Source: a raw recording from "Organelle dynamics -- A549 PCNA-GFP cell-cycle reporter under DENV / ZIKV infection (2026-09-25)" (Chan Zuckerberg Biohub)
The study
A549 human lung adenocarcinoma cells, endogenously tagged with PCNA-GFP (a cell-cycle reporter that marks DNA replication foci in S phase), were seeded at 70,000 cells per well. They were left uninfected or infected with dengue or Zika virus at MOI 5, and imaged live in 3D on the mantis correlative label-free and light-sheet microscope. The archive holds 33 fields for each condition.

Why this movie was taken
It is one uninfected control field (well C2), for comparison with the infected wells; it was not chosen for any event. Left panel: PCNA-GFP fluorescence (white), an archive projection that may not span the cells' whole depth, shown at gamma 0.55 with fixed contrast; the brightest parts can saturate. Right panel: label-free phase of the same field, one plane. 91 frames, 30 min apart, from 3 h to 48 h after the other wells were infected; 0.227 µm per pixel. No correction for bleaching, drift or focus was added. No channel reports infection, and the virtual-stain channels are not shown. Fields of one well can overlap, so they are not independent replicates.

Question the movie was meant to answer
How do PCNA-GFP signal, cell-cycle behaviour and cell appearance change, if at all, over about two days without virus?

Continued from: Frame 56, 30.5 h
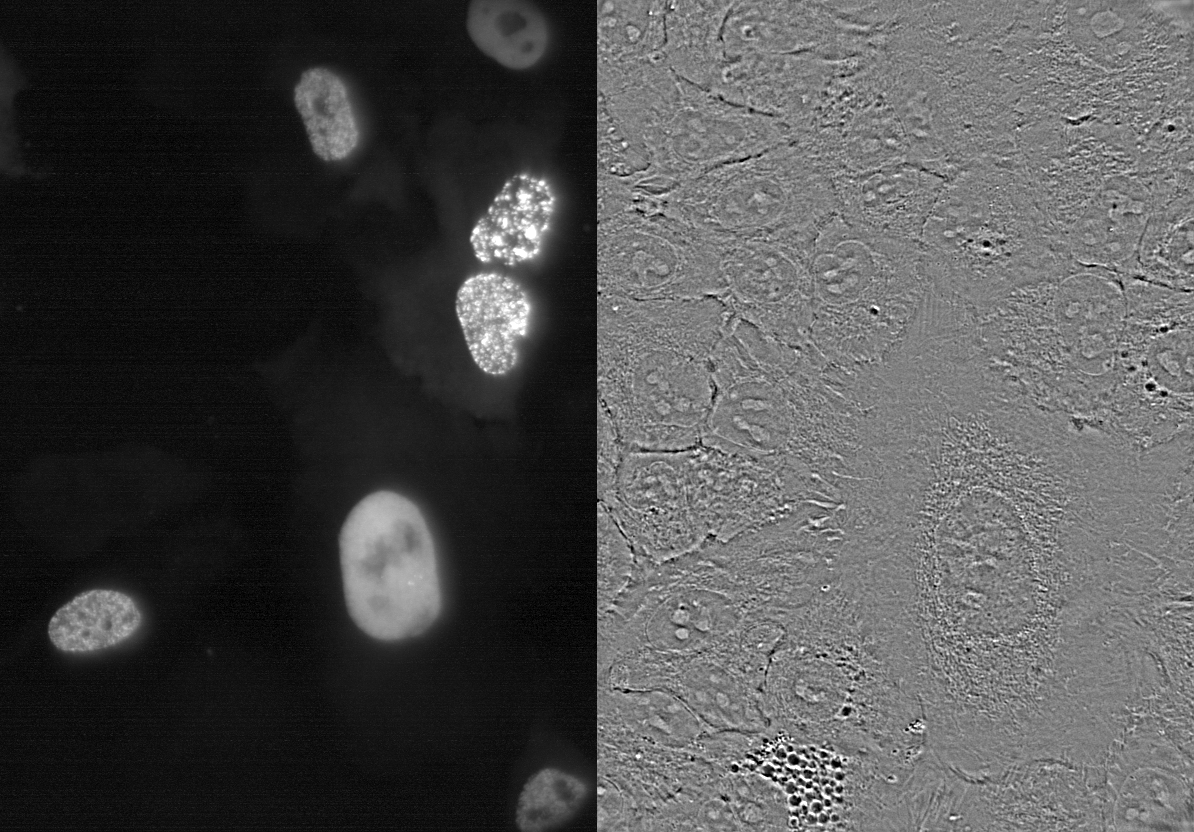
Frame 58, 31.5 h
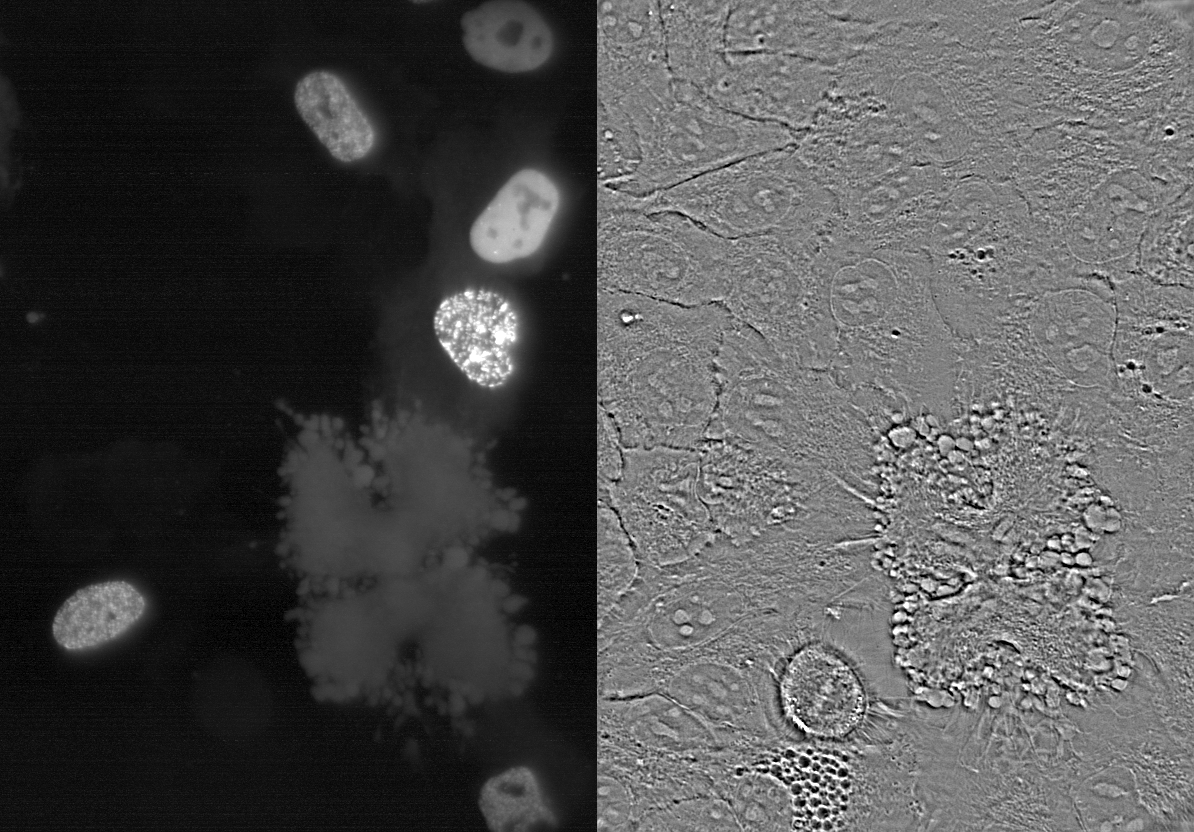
The large cell goes from G2 into mitosis and apparently starts cleaving within an hour. At 31.0 h it has rounded up on retraction fibres and PCNA fills the whole cell, so its nuclear envelope has broken down. That puts G2 at about 4.5 h and confirms that its earlier foci marked S phase. Faint PCNA-poor bars meet at angles near the middle, probably condensed chromosomes aligned on a branched plate instead of a single one. By 31.5 h its cortex is blebbing and furrows divide it into four lobes, joined near the middle. A multipolar spindle, likelier in a polyploid cell with extra centrosomes, would explain both the branched pattern and the four furrows, though no spindle marker is present. Blebbing could also mean death, but it is common when the cortex contracts during cytokinesis.

The upper of the two sisters finishes S phase: its bright foci at 31.0 h are almost all gone by 31.5 h, after about 14 h of replication. Its sister's foci are coarsening behind it.

Beside the vacuolated cell, a nearly unlabelled cell has rounded with faint diffuse GFP, probably a low expresser in mitosis.

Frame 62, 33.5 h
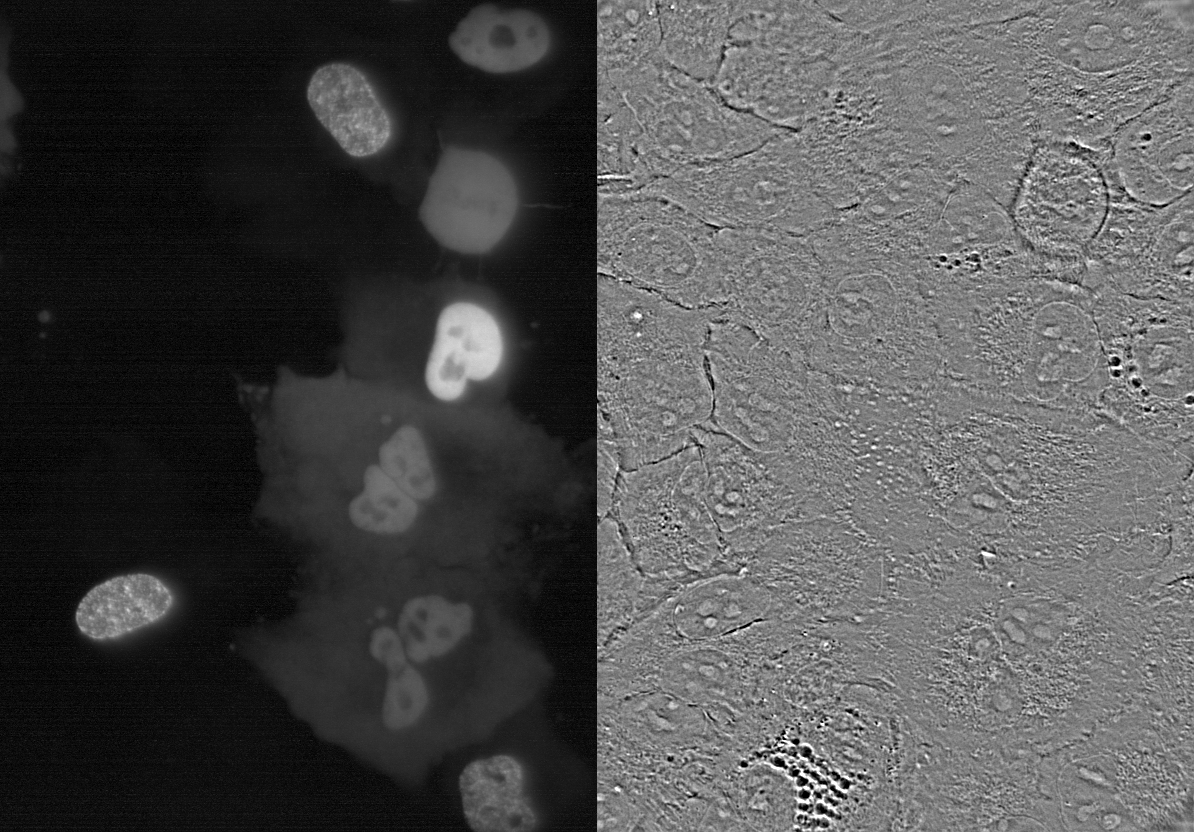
The large cell exits mitosis alive, but its four-way cleavage fails in part. By 32.0 h the blebs subside and each of the four lobes holds one nucleus that has begun re-importing PCNA, so chromosomes were split into at least four sets; this makes a multipolar spindle much likelier and argues against death. By 32.5 h the lobes have merged in pairs, most simply because two furrows regressed, perhaps for lack of a stable midzone. Two multinucleate cells result: the upper has two apposed nuclei, the lower one oval nucleus and a pinched, two-part one. Unequal chromosome sets are probable.

The upper sister rounds by 33.5 h with PCNA throughout and a faint darker band across it, probably PCNA-excluding metaphase chromosomes. Its G2 lasted about 2 h and its whole cycle about 24 h. Its sister's foci enlarge, dwindle at 33.0 h and vanish by 33.5 h, so the pair finished S about 2 h apart.

The rounded low expresser becomes two touching, domed bodies separated by a seam at 32.0 h and these flatten by 32.5 h, so it probably divided.

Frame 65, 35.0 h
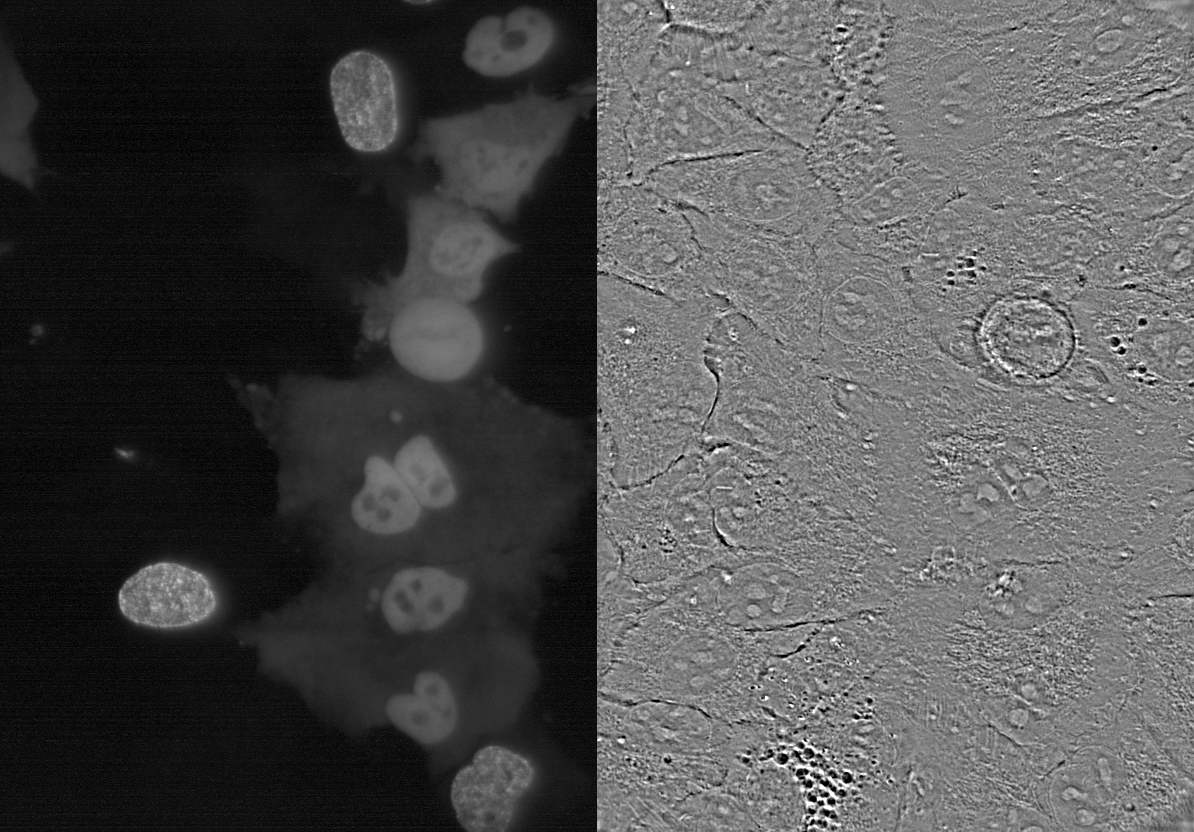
Both upper-right sisters pass through mitosis, and here the division is bipolar. The upper one splits into two separate, blebbing daughters by 34.0 h, confirming that the rounded cell was in metaphase. The daughters flatten by 34.5 h, and faint nuclei brighten above their cytoplasm by 35.0 h as PCNA is re-imported. The lower sister's nucleus is compacting but intact at 34.5 h. At 35.0 h its PCNA fills a sphere crossed by a PCNA-poor band, matched in phase, so envelope breakdown and chromosome alignment took at most about 30 min. Its G2 lasted roughly 1–1.5 h, so it trails its sister by about 1.5 h.

The large cell's progeny stay multinucleate as their nuclei regain PCNA. Small PCNA-containing bodies persist beside the nuclei in both cells, probably micronuclei from missegregated chromosomes.

The left nucleus, about 10.5 h into S phase, develops a focus-lined rim, suggesting mid S. An unlabelled cell at the top rounds at 34.0 h and is replaced by two touching cells, probably daughters.

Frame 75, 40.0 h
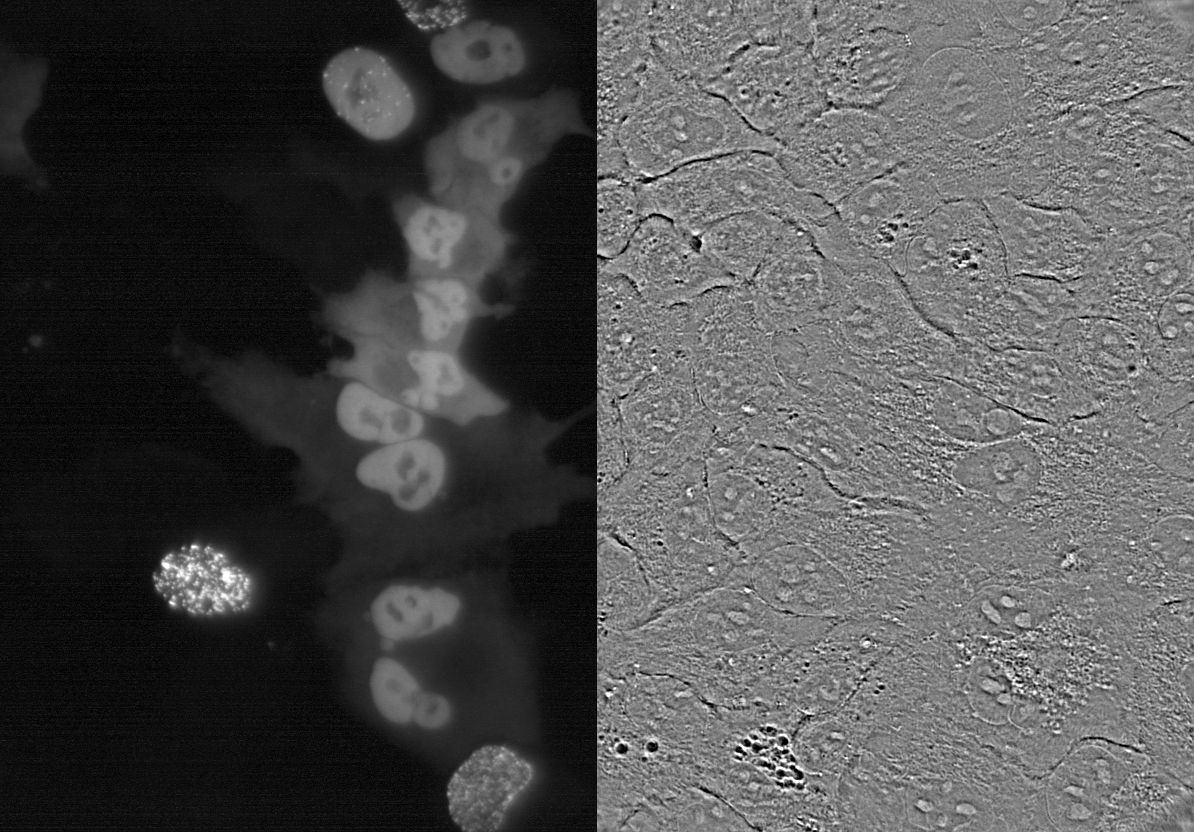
The S-phase wave is closing in one cell while the newest generation settles into G1. The top nucleus coarsens its foci from 37.5 to 39.5 h, then by 40.0 h is larger and smooth apart from dots mainly at its rim. It is therefore finishing about 14 h of replication, as the large nucleus did. The left nucleus is slower: after 15.5 h its PCNA sits in large, bright clusters, typical of late S. The bottom nucleus stays finely punctate.

The lower sister has split into two daughters by 36.0 h, confirming metaphase. All four granddaughters concentrate PCNA in smooth, often deeply lobed nuclei, fitting G1. The uppermost also has a small round body beside its nucleus, possibly a micronucleus from a missegregated chromosome.

The large cell's multinucleate progeny remain alive and smooth, about 8 h after mitosis, so neither delay nor arrest can yet be judged.

The unlabelled, vacuolated cell rounds up at 36.0 h and by 36.5 h has respread with a smaller vesicle cluster beside a blebbing body, so it has probably divided. Another unlabelled cell rounds at 38.5 h and is two blebbing bodies by 39.0 h, probably daughters, so proliferation continues despite crowding.

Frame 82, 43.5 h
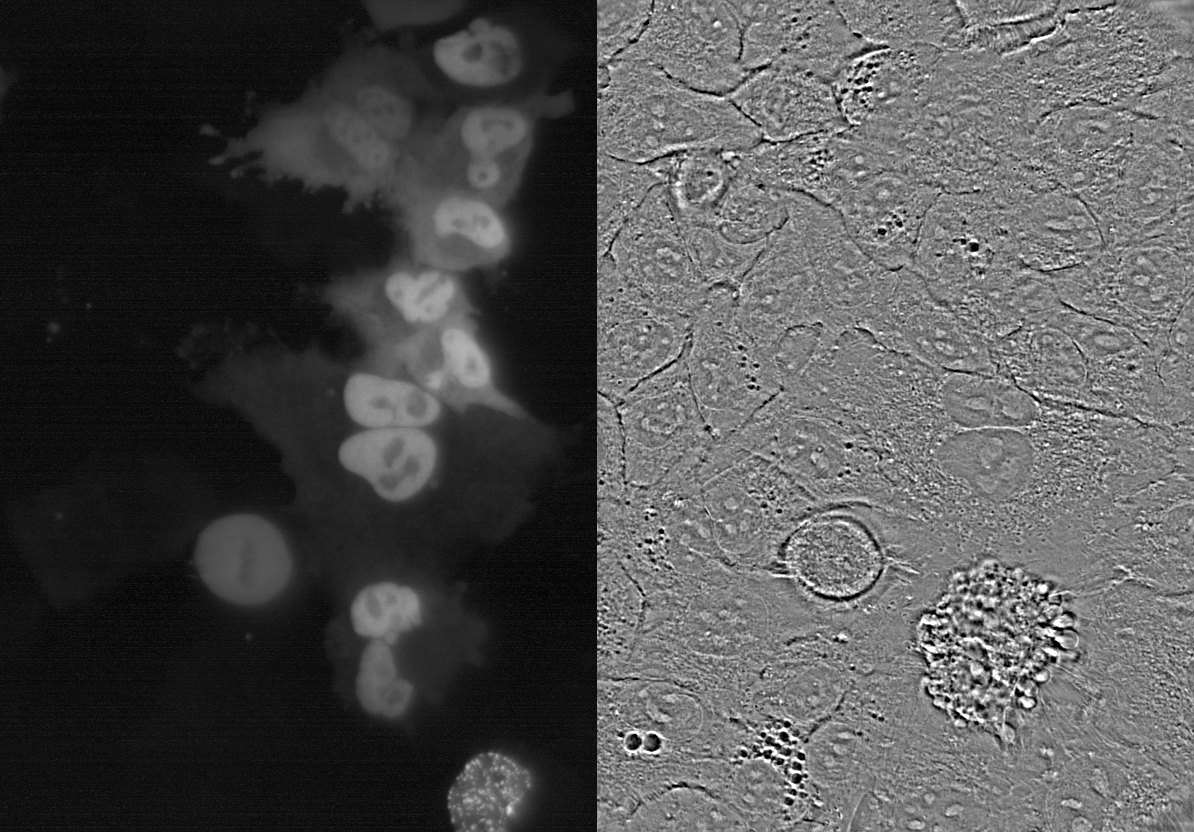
Mitosis and probable death now occur side by side. The left cell finishes S phase: its few, bright late foci at 40.5 h are almost gone by 41.0 h, after about 16.5 h of replication. At 43.0 h PCNA fills the contracting cell, so G2 lasted about 2 h, and by 43.5 h a PCNA-poor band marks the aligned chromosomes. The top nucleus, intact at 42.0 h, gives way to diffuse PCNA in a blebbing cell by 42.5 h and two dim nuclei by 43.5 h. It has divided its chromosomes, though cleavage is not resolved. A further nucleus at the top edge has nearly lost its late foci by 41.5 h, and PCNA fills its rounded cell at 43.5 h, so it too has reached mitosis about 2 h after S.

The lower multinucleate cell abruptly contracts into a heavily blebbed mass at 43.5 h, yet its nuclei retain PCNA, which argues against mitosis. Apoptosis about 12 h after the failed multipolar division is likely, perhaps from aneuploidy or p53 signalling, but one frame cannot exclude reversible blebbing. Its sister stays flat and focus-free.

The bottom nucleus's foci fade at 42.5–43.0 h and return fewer and brighter at 43.5 h, suggesting a lull before late S. Two unlabelled cells round and become touching pairs.

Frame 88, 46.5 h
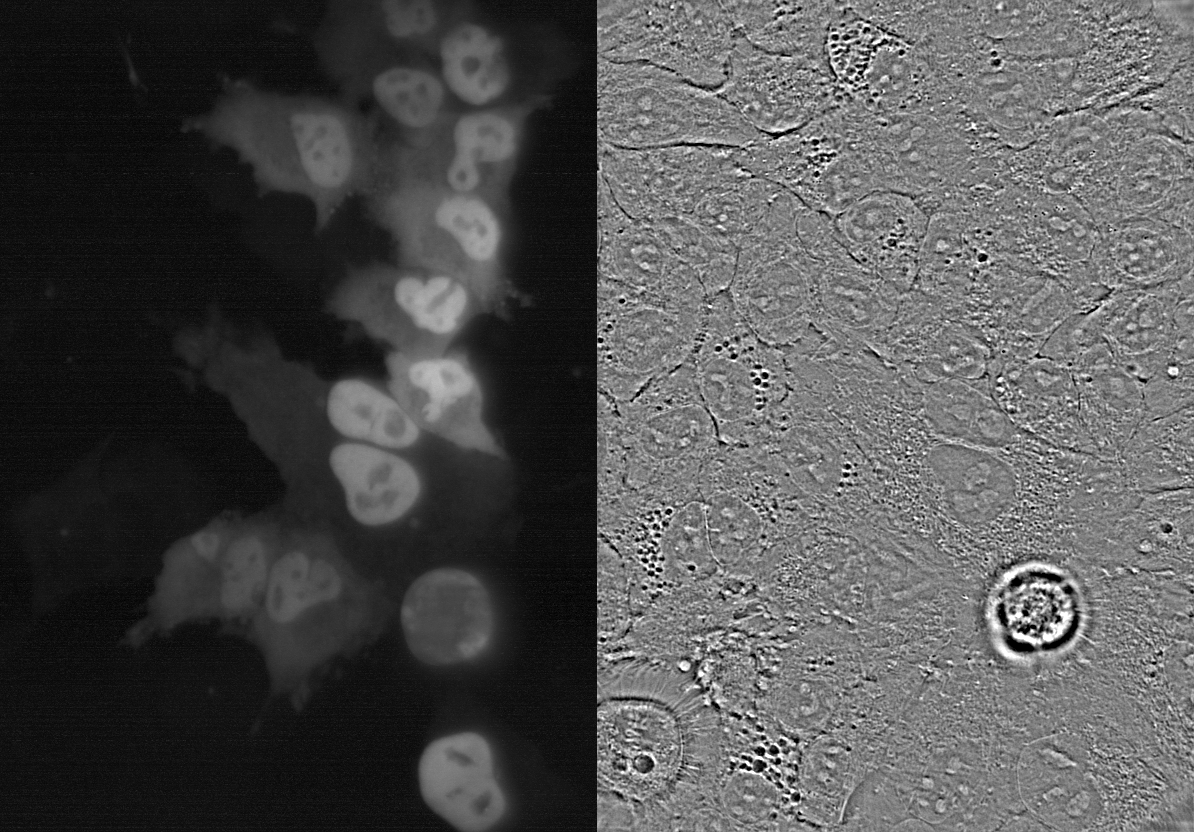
The lower multinucleate cell dies, resolving the earlier doubt. Its nuclei shrink by 44.0 h, and by 44.5 h PCNA fills the cell and its blebs, so the nuclear barrier has probably failed. It sheds fragments at 45.0 h, then becomes a smooth, refractile sphere that does not respread. Apoptosis is likely, though no caspase marker confirms it; retained GFP argues against complete membrane rupture.

The left cell leaves metaphase within 30 min: two chromosome sets and a dividing, blebbing cortex appear by 44.0 h, and nuclei re-import PCNA by 45.0 h. A small extra body beside one nucleus may be a micronucleus. The top cell's two nuclei move apart, supporting completed cleavage.

The bottom nucleus peaks in focus brightness at 44.0–44.5 h and is nearly smooth by 45.0 h, finishing roughly 16 h of replication. The surviving multinucleate cell remains focus-free about 14.5 h after mitosis, suggesting prolonged G1 or arrest, but the four granddaughters also lack foci at 11–12.5 h, and the bottom nucleus itself spent about 13 h in G1, so neither delay is yet exceptional.

Unlabelled cells still divide: one near the lower left shows a spoked ring at 46.0 h, probably prometaphase chromosomes, and is blebbing at 46.5 h. Its neighbour, which carries two large dark droplets, is rounded on retraction fibres at 46.5 h, probably in mitosis.

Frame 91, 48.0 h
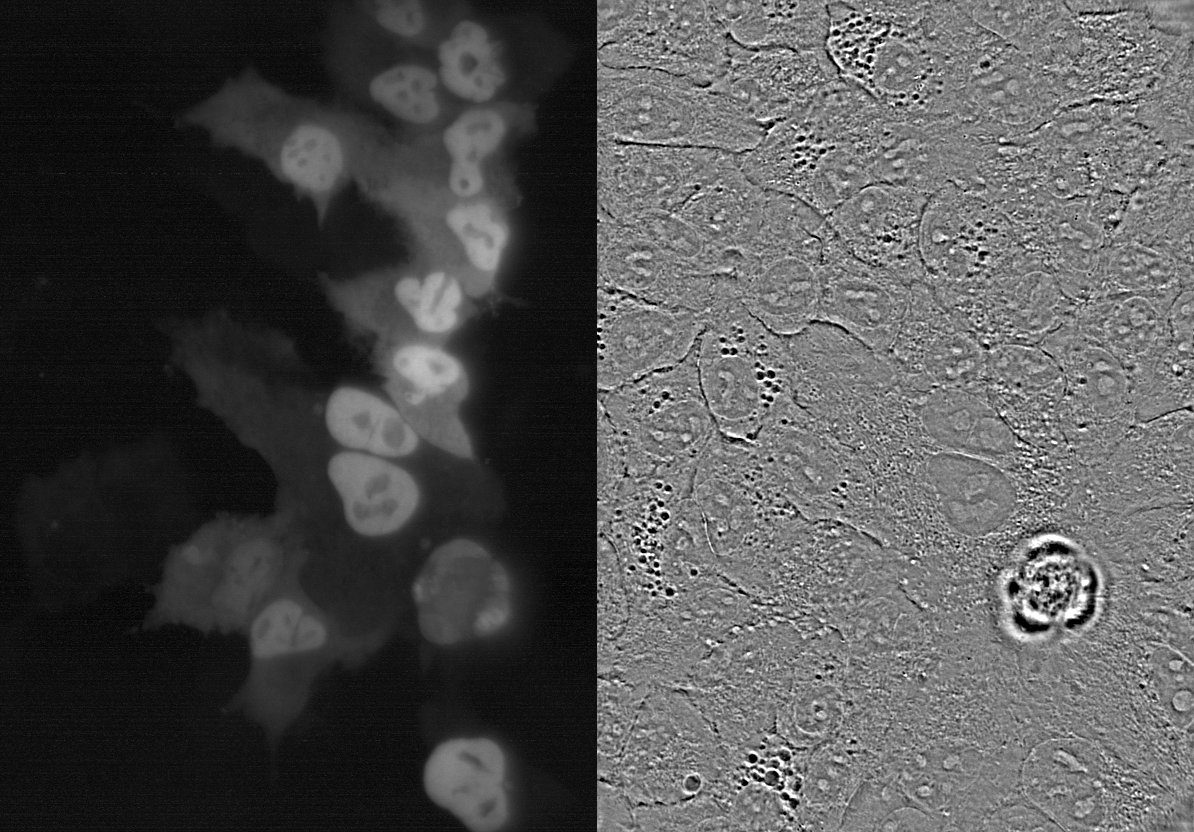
No labelled nucleus visibly enters S phase, so this field ends with its reporter cells in gap phases. The four granddaughters keep smooth, lobed nuclei about 12.5–14 h after mitosis, longer than their mothers' 8–9.5 h G1 but close to the bottom nucleus's 13 h. They may be delayed in what is now a nearly confluent layer, or simply lie within the normal spread. The nucleus in the upper right corner has now gone about 30 h without foci, an interval that began while the layer was still open; that points to a long gap phase or cell-cycle exit with causes other than crowding. The surviving multinucleate cell is also smooth at about 16 h. The bottom nucleus stays intact and smooth, giving a G2 of at least 3 h.

The left cell's daughters separate further. One nucleus becomes compact and distinct, while the sister beside the small body contracts and its nucleus blurs into the cytoplasm. Thickening probably explains this, though a leaky nuclear envelope is possible.

The dead cell's outline bulges into lobes by 48 h, yet it retains GFP. The rounded unlabelled cell with large droplets is replaced at 47.0 h by a smaller droplet-bearing cell touching a second body across a narrow dark junction, then respreads; it has probably divided, although the second body lies at the field's edge.

